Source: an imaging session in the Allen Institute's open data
# Somatostatin cells in visual cortex respond more strongly to pictures when the mouse starts to move

The mouse in this session had all but given up its task. It sat through an hour of flashing photographs, shuffled forward in bouts that mostly lasted under three seconds, and at one point nearly shut the eye that faced the screen. This restlessness exposed something in the somatostatin (Sst) interneurons of its primary visual cortex. In the first second and a half of a movement, the typical cell's response to a picture was nearly three times its resting size. During the few spells of sustained running, which was twice as fast, about 60% of that response remained. These inhibitory cells seemed to care more about the change of state than about speed.

Otherwise they were strikingly tied to the screen. They were selective among pictures, nearly silent without them, and mostly driven far higher by a film than by any picture in the task. One cell of the thirteen broke the pattern: it largely ignored the pictures and reported the starts themselves.

## The circuit and the experiment

From other work, most Sst cells in the upper cortical layers collect excitation from many nearby pyramidal neurons and return inhibition to pyramidal dendrites. Their excitatory synapses are weak for a single spike but strengthen greatly during a burst (Pala and Petersen, 2015, in somatosensory cortex). They and the VIP interneurons, another inhibitory class, suppress each other. Sst cells are thus placed to turn strong, sustained local activity into a brake on dendritic input.

Here, 13 Sst cells were imaged with the calcium indicator GCaMP6f in a five-month-old male mouse. They lay 275 µm deep, around lower layer 2/3, in a field of about 400 by 350 µm. Eight photographs, familiar from nine earlier sessions, appeared for 250 ms every 750 ms. One picture repeated, typically 12 times, and then changed. Licking after a change earned water. About 4% of flashes were omitted, for the first time in this animal's training. Five minutes of grey screen came before and after the task, followed by ten showings of a 30-second film.

The mouse answered only 16 of 323 changes. That rate of 5% matched its rate on sham changes (2 of 42), so the session shows cortex under nearly passive viewing.

Responses below are rises in fluorescence, corrected for the glow of surrounding tissue and for the fading tail of the previous flash. A large constant background makes the percentages smaller than the true changes. Fluorescence does not grow in proportion to spiking, so a tripled response need not mean three times the spikes.

## 1. The cells divide the pictures among themselves

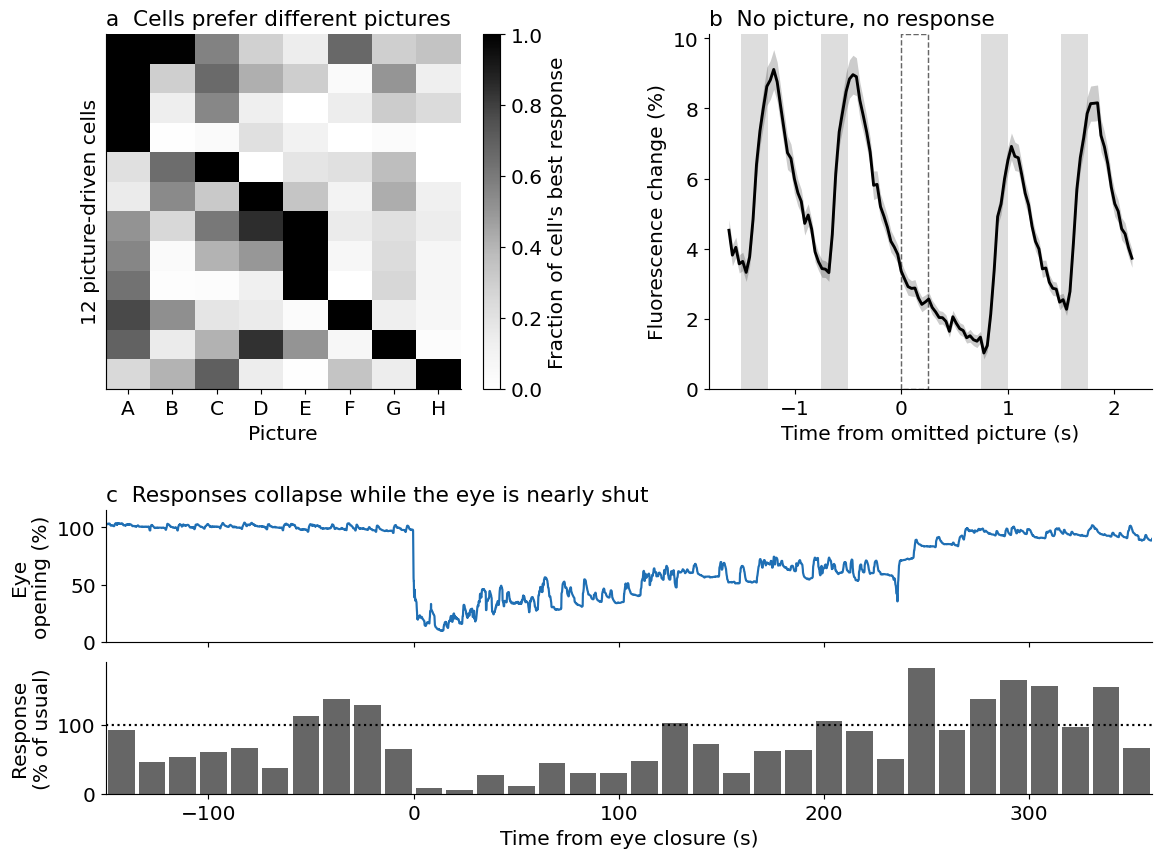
Twelve of the 13 cells responded clearly to the pictures, and all twelve discriminated among them (panel a). The typical cell responded measurably to six pictures, but only two reached half of its maximum. Seven of the eight pictures were some cell's favourite. Lifetime sparseness, which runs from 0 for equal responses to 1 for a single effective picture, had a median of 0.48. The most selective cell reached 0.88, with a response to its best picture almost five times that to its second best.

The median cell gave a detectable response to 77% of the flashes of its best picture, and an average flash recruited about four of the twelve cells. Eleven cells reached half of their peak 90 to 180 ms after picture onset. Together, the cells identified the picture on 73% of single held-out flashes, where chance is 12.5%.

Neighbours resembled each other. Cells less than 150 µm apart had mildly similar preferences (mean correlation 0.24), whereas cells more than 250 µm apart did not (−0.17). Flash-to-flash fluctuations were shared by all 66 pairs, and more strongly by near pairs than far ones (0.25 against 0.14 in the still mouse).

The probable reason is that each cell pools the pyramidal neurons around it and so inherits their view of one patch of the picture. Receptive fields were not mapped, so this is an inference. Either way, the pattern of Sst activity within this small field differed from one picture to the next.

## 2. Without a pattern on the retina, the cells fall quiet

On the grey screen, the median cell produced 0.2 detectable calcium events per minute, against 2.5 during the pictures and 17 during the film. Five cells produced none in nearly ten minutes of grey. These events are only the larger transients, so steady low firing could have gone unseen.

The 196 omitted flashes evoked nothing in the population; fluorescence simply went on decaying (panel b above). This agrees with the wider dataset, in which pictures drive Sst cells and omissions drive VIP cells (Najafi and colleagues, 2025). It held here on the first day the mouse met an omission.

The mouse then supplied an experiment of its own. Twenty-seven minutes into the task, the eye facing the screen abruptly closed to a slit, and it took about four minutes to reopen (panel c). For the first 50 seconds, the summed response fell to 11% of its usual size for those pictures. No equally long stretch with the eye open fell below 32%. Responses recovered with the eyelid, to 30% in the next minute, about 70% in the following two, and 107% afterwards. The animal was awake, licking 33 times in those first 50 seconds.

An hour of strict rhythm therefore produced little or no rhythmic activity that the cells could sustain by themselves. They behaved as followers of visually driven excitation.

## 3. Starting to move nearly triples the visual response

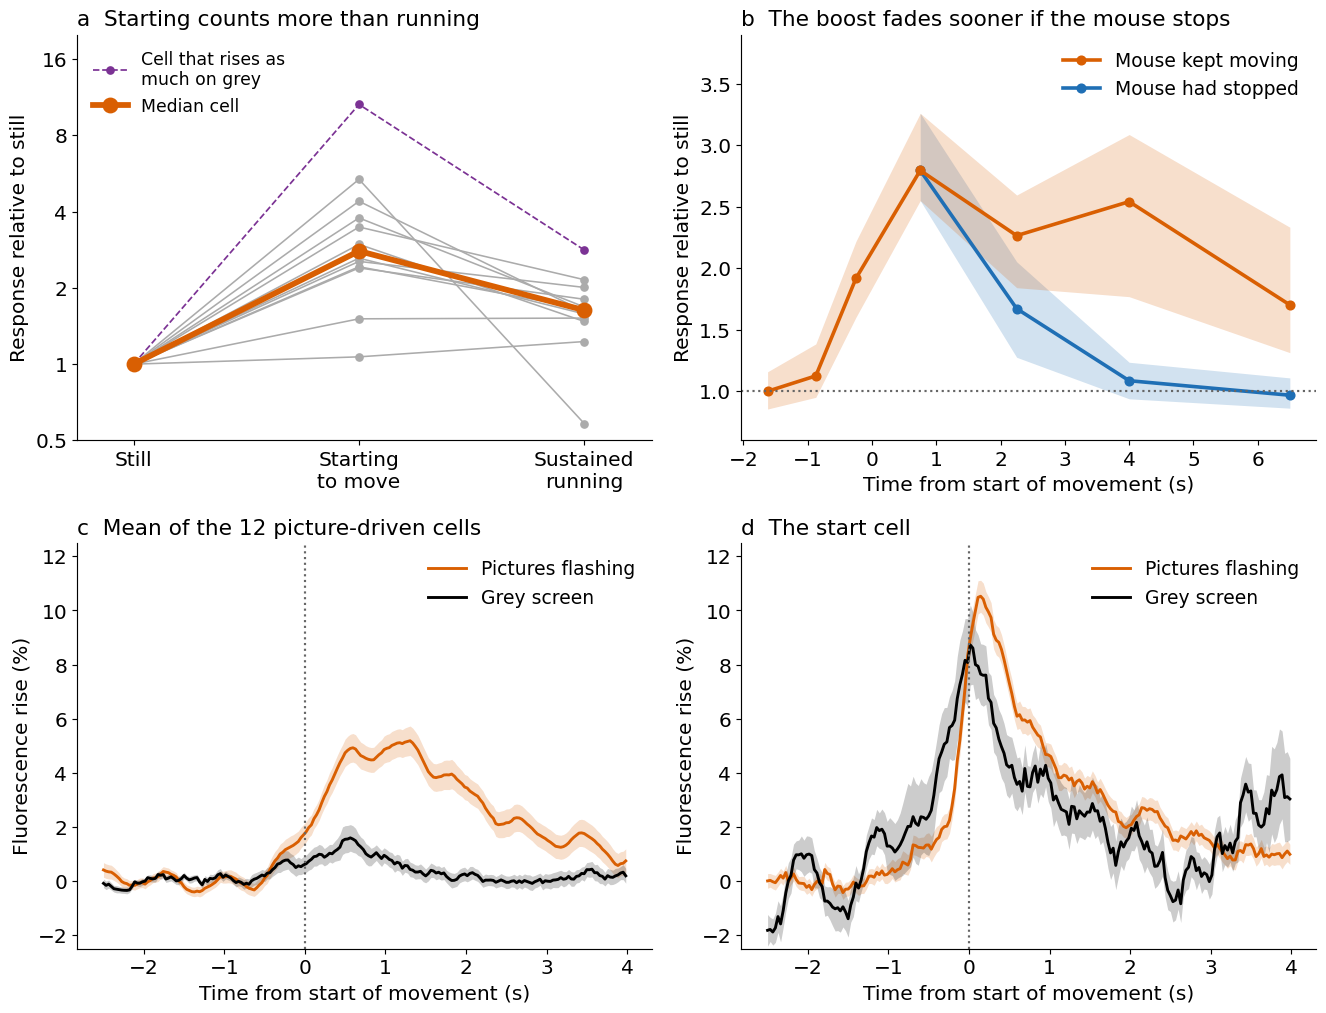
The mouse set off from rest 139 times while viewing pictures. In the first 1.5 seconds, the median cell's response was 2.8 times its response in the still mouse to the same picture at the same stage of the session (95% interval 2.5 to 3.1; panel a). Randomly shifted start times never gave more than 1.8. The boost was absent a second before the running disc turned and was already growing as it began to turn. After three to five seconds it had all but gone (1.1) if the mouse had stopped, as it usually had, but was still about 2.5 if the mouse kept moving (panel b).

Once the mouse had been running for five seconds or more, the factor was only 1.6 (1.2 to 2.0). Yet it was then moving twice as fast, 6.8 against 3.4 cm/s, and its pupil was wider. Ten of the twelve cells were boosted more by starting than by sustained running, and within the 29 longest bouts the factor fell from 2.5 to 1.8. Other ways of measuring the response or defining a run gave about 2.0 to 2.8 for starts and 1.4 to 2.0 for sustained running. Long runs came in only a few spells, however, and in the last of these they boosted responses as much as starts did (1.9 against 1.7).

The boost acted roughly as a multiplier, about doubling the pooled responses to best, middling and weak pictures alike. It needed something to multiply. On the grey screen, 21 similar starts raised mean fluorescence by 1.0%, against 4.2% during pictures (panel c). Only five of the twelve cells rose reliably on grey, while eleven did during pictures.

Licking did not explain the boost, which was unchanged in starts without licks. Nor did measured eye movements: the factor was 3.1 for starts with the smallest gaze shifts and 2.9 for those with the largest. A weaker version appeared without any locomotion. In the motionless mouse, responses were 1.6 times larger while the pupil was widening quickly than while it was narrowing quickly.

Each cell had its own susceptibility, which repeated across alternate starts (rank correlation 0.9). The cell with the largest picture responses was almost exempt, with a factor of 1.1. Because of its weight, the summed response of all twelve rose less than the median cell's, by a factor of 2.1.

Locomotion is known to enhance the visual responses of Sst cells, although a simple account in which running recruits VIP cells to silence them predicts the opposite (Pakan and colleagues, 2016; Dipoppa and colleagues, 2018). This session adds that the enhancement can be largest in the first seconds of a bout. Its timing resembles that of noradrenergic axons in cortex, which track pupil dilation and fade after walking begins, while cholinergic axons stay active throughout (Reimer and colleagues, 2016). My guess is that a burst of noradrenaline supplies the peak and acetylcholine the lower plateau. Neither was measured. The Sst cells could also inherit the whole effect from the pyramidal neurons that drive them.

## 4. Two cells follow the animal more than the screen

One cell responded to no picture by more than 2% and barely followed the film. At the start of a movement, however, its fluorescence jumped by about 10%, much the same with pictures or on grey (panel d above). It responded detectably to 70% of starts and reached half of its peak 0.1 to 0.3 seconds before the disc got under way. It also responded when the mouse began licking without walking. During sustained running it sat at its resting level.

Brain movement is the obvious rival explanation. But the cell responded equally at starts with the smallest and the largest sideways shifts of the tissue, and the shift persisted through sustained running, when the cell was quiet. Movement in depth could not be measured directly.

This start cell carries a signal with about the timing needed for the boost in its neighbours. Nothing suggests that it is the source: in the resting mouse, its fluctuations did not predict their responses (correlation 0.06, within chance).

A second cell mixed the two roles. It produced 28 of the 58 events that the whole population generated on the grey screen, and it rose as much at starts there as during pictures, by about 5%. Its apparent boost, the largest of all (dashed in panel a), was therefore mostly a response to movement itself. The part locked to the flash grew about 2.5-fold, as in its neighbours. That weak visual response was also late, reaching half of its peak at 310 ms, just after the picture had vanished, which suggests that picture offset drove it.

Sst cells comprise many subtypes, and this genetic label is known to catch a few other interneurons. These two may belong to types with stronger direct input from arousal systems. With one example of each, that is a guess.

## 5. Repetition wears away weak responses faster than strong ones

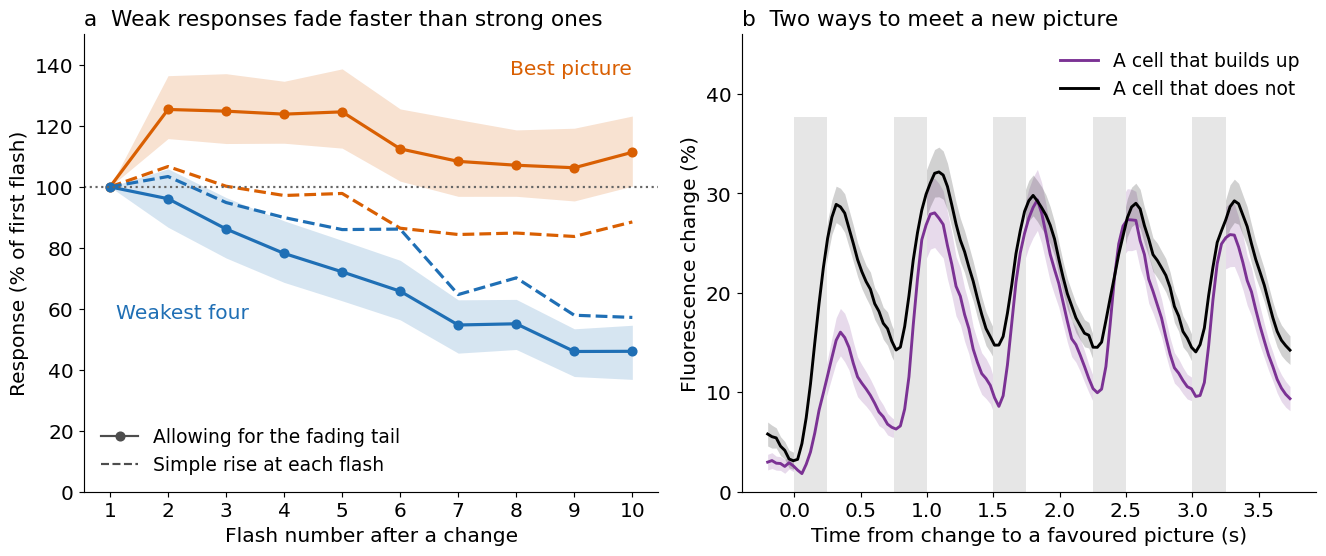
A changed picture evoked a summed response 35% larger than the last repeat of the old one, and the difference remained when the mouse neither licked nor moved. The cells thus registered changes that the animal did not act on. But they did not mark the change with a sharp burst. Their summed response was highest on the second flash, mainly because of two cells, and declined over several seconds.

The decline depended on the picture (panel a). By the eighth to tenth flash, responses to each cell's four weakest pictures had fallen to 48% of their first value, while responses to its best picture stood at 110%. Measured as the simple rise at each flash, with no allowance for the fading tail, both fell, to 62% and 85%. Pictures were ranked on separate trials, so this is not chance extremes returning to the average.

Part of the contrast is carry-over. A first response was 1.3 to 1.8 times larger, depending on how the calcium tail was removed, when the preceding picture had driven that cell well. Lingering calcium could produce this without any extra spikes. The carry-over was largely gone by the fourth flash, however, and the gap kept widening. From flashes three to five until flashes eight to ten, best responses lost 13% and weak ones 37%. Weak ones still lost 32% when the preceding picture had also been weak.

In absolute terms the best responses lost more, about two percentage points of fluorescence against one. Repetition probably weakens the drive from every picture, pushing weak inputs towards threshold while strong ones stay well above it. Inhibition during a repeated picture would then come increasingly from the cells that prefer it.

Two cells built up strongly at first (panel b shows one). For their two favourite pictures, the second flash evoked 2.0 and 1.5 times the first response, while the other cells ranged from about 1.0 to 1.4. The two lay 55 µm apart and had similar preferences (correlation 0.76). Sst cells in visual cortex are known to include a depressing majority and a sensitizing minority (Heintz and colleagues, 2022). Facilitating synapses are a candidate cause, although they are usually measured over much shorter intervals than 750 ms. The indicator's own nonlinearity may contribute.

## 6. A film reveals how much range the pictures leave unused

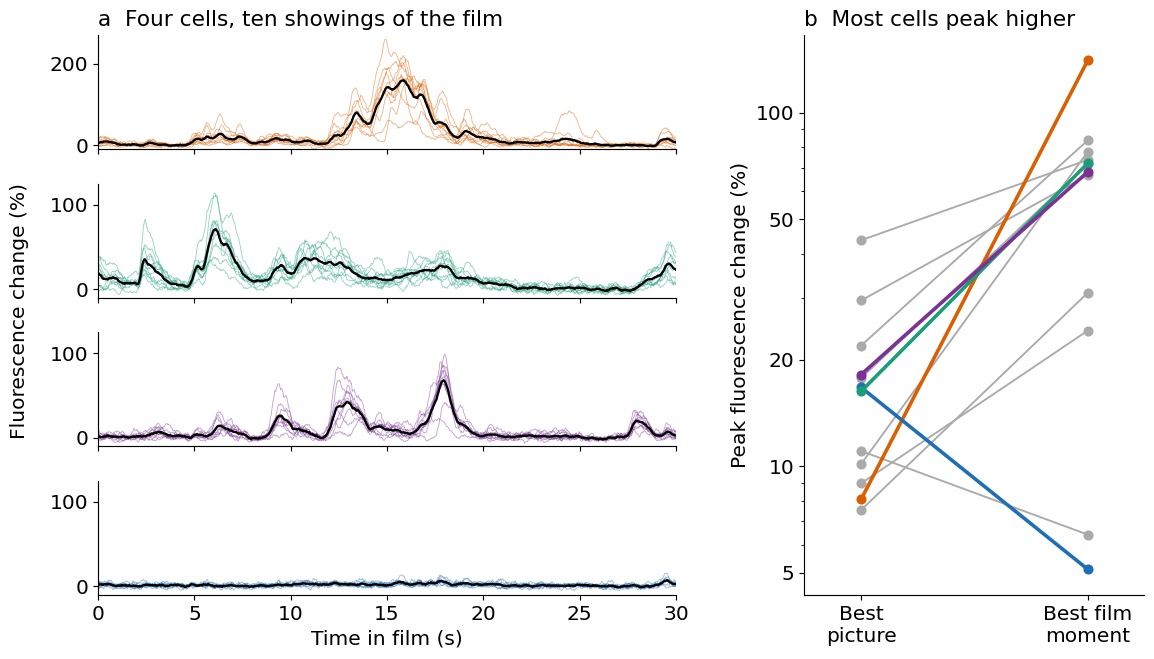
Ten of the twelve picture-driven cells peaked higher during the film than for their best picture. The median ratio across all twelve was 3.8. The mouse was still for more than nine-tenths of the film, so locomotion cannot account for this. Different cells peaked at different moments, and each did so repeatably: across all 13, the median correlation between single showings was 0.69.

The extreme case was one of the weakest responders in the task. It reached 8% for its best picture and about 140% during one passage of the film. Those five minutes held 74% of its summed event activity for the whole 75-minute session. The most picture-selective cell did the reverse, reaching 17% for its one picture and only 5% in the film. A cell that looks feeble under one set of stimuli may simply be waiting for another.

The film's advantage probably comes from continuous, moving input, which suits facilitating synapses and lets calcium accumulate. It also offers many more scenes from which a cell can find a favourite. Average fluorescence above the grey-screen level was only about three times that in the task, where pictures filled a third of the time, so duration alone could explain much of the difference.

Film responses fell by 31% after the first two showings, with a decline in eleven of twelve cells, and then held level. Across days, familiarity is reported to increase Sst activity in layer 4 (Hayden and colleagues, 2021). Over these few minutes, activity went the other way.

## 7. The population does not tire over the hour

After more than 3,000 flashes, the summed response in the last 20 minutes was 99% of that in the first 20. Preferences held as well. The patterns of the first period identified 72% of the pictures shown in the last.

The steady total hid opposing changes. The share of flashes seen while running fell from 30% to 10%, which removed much of the movement boost. Meanwhile, in the still mouse, about half of the cells increased their responses 1.5- to 3-fold, and the rest changed little. Some of this was probably a drifting focus. Measured against the surrounding tissue, the cells' resting brightness ended at 0.6 to 1.4 times its early level, and those that brightened tended to gain response. Most of the increases remained after allowing for brightness.

The resting pupil widened by about a quarter over the same period, so a slow rise in arousal is possible, although the mouse moved less and the opening between its eyelids shrank by a fifth. The resting position of the eye also drifted, which could have favoured some receptive fields over others. This session cannot separate any of these from plasticity.

## What this suggests about the circuit

In this one patch of one mouse, Sst activity behaved roughly as the product of two things: how well the scene suited each cell, and whether the animal was moving, above all whether it had just begun. Repetition then trimmed the responses, the weakest by the largest fraction. Pyramidal and VIP cells were not recorded, so the consequences are conjecture. If these signals translate into transmitter release, pyramidal dendrites receive a surge of picture-specific inhibition for a few seconds whenever the animal sets off. That could keep the cortex in balance at the moment arousal raises its excitability.

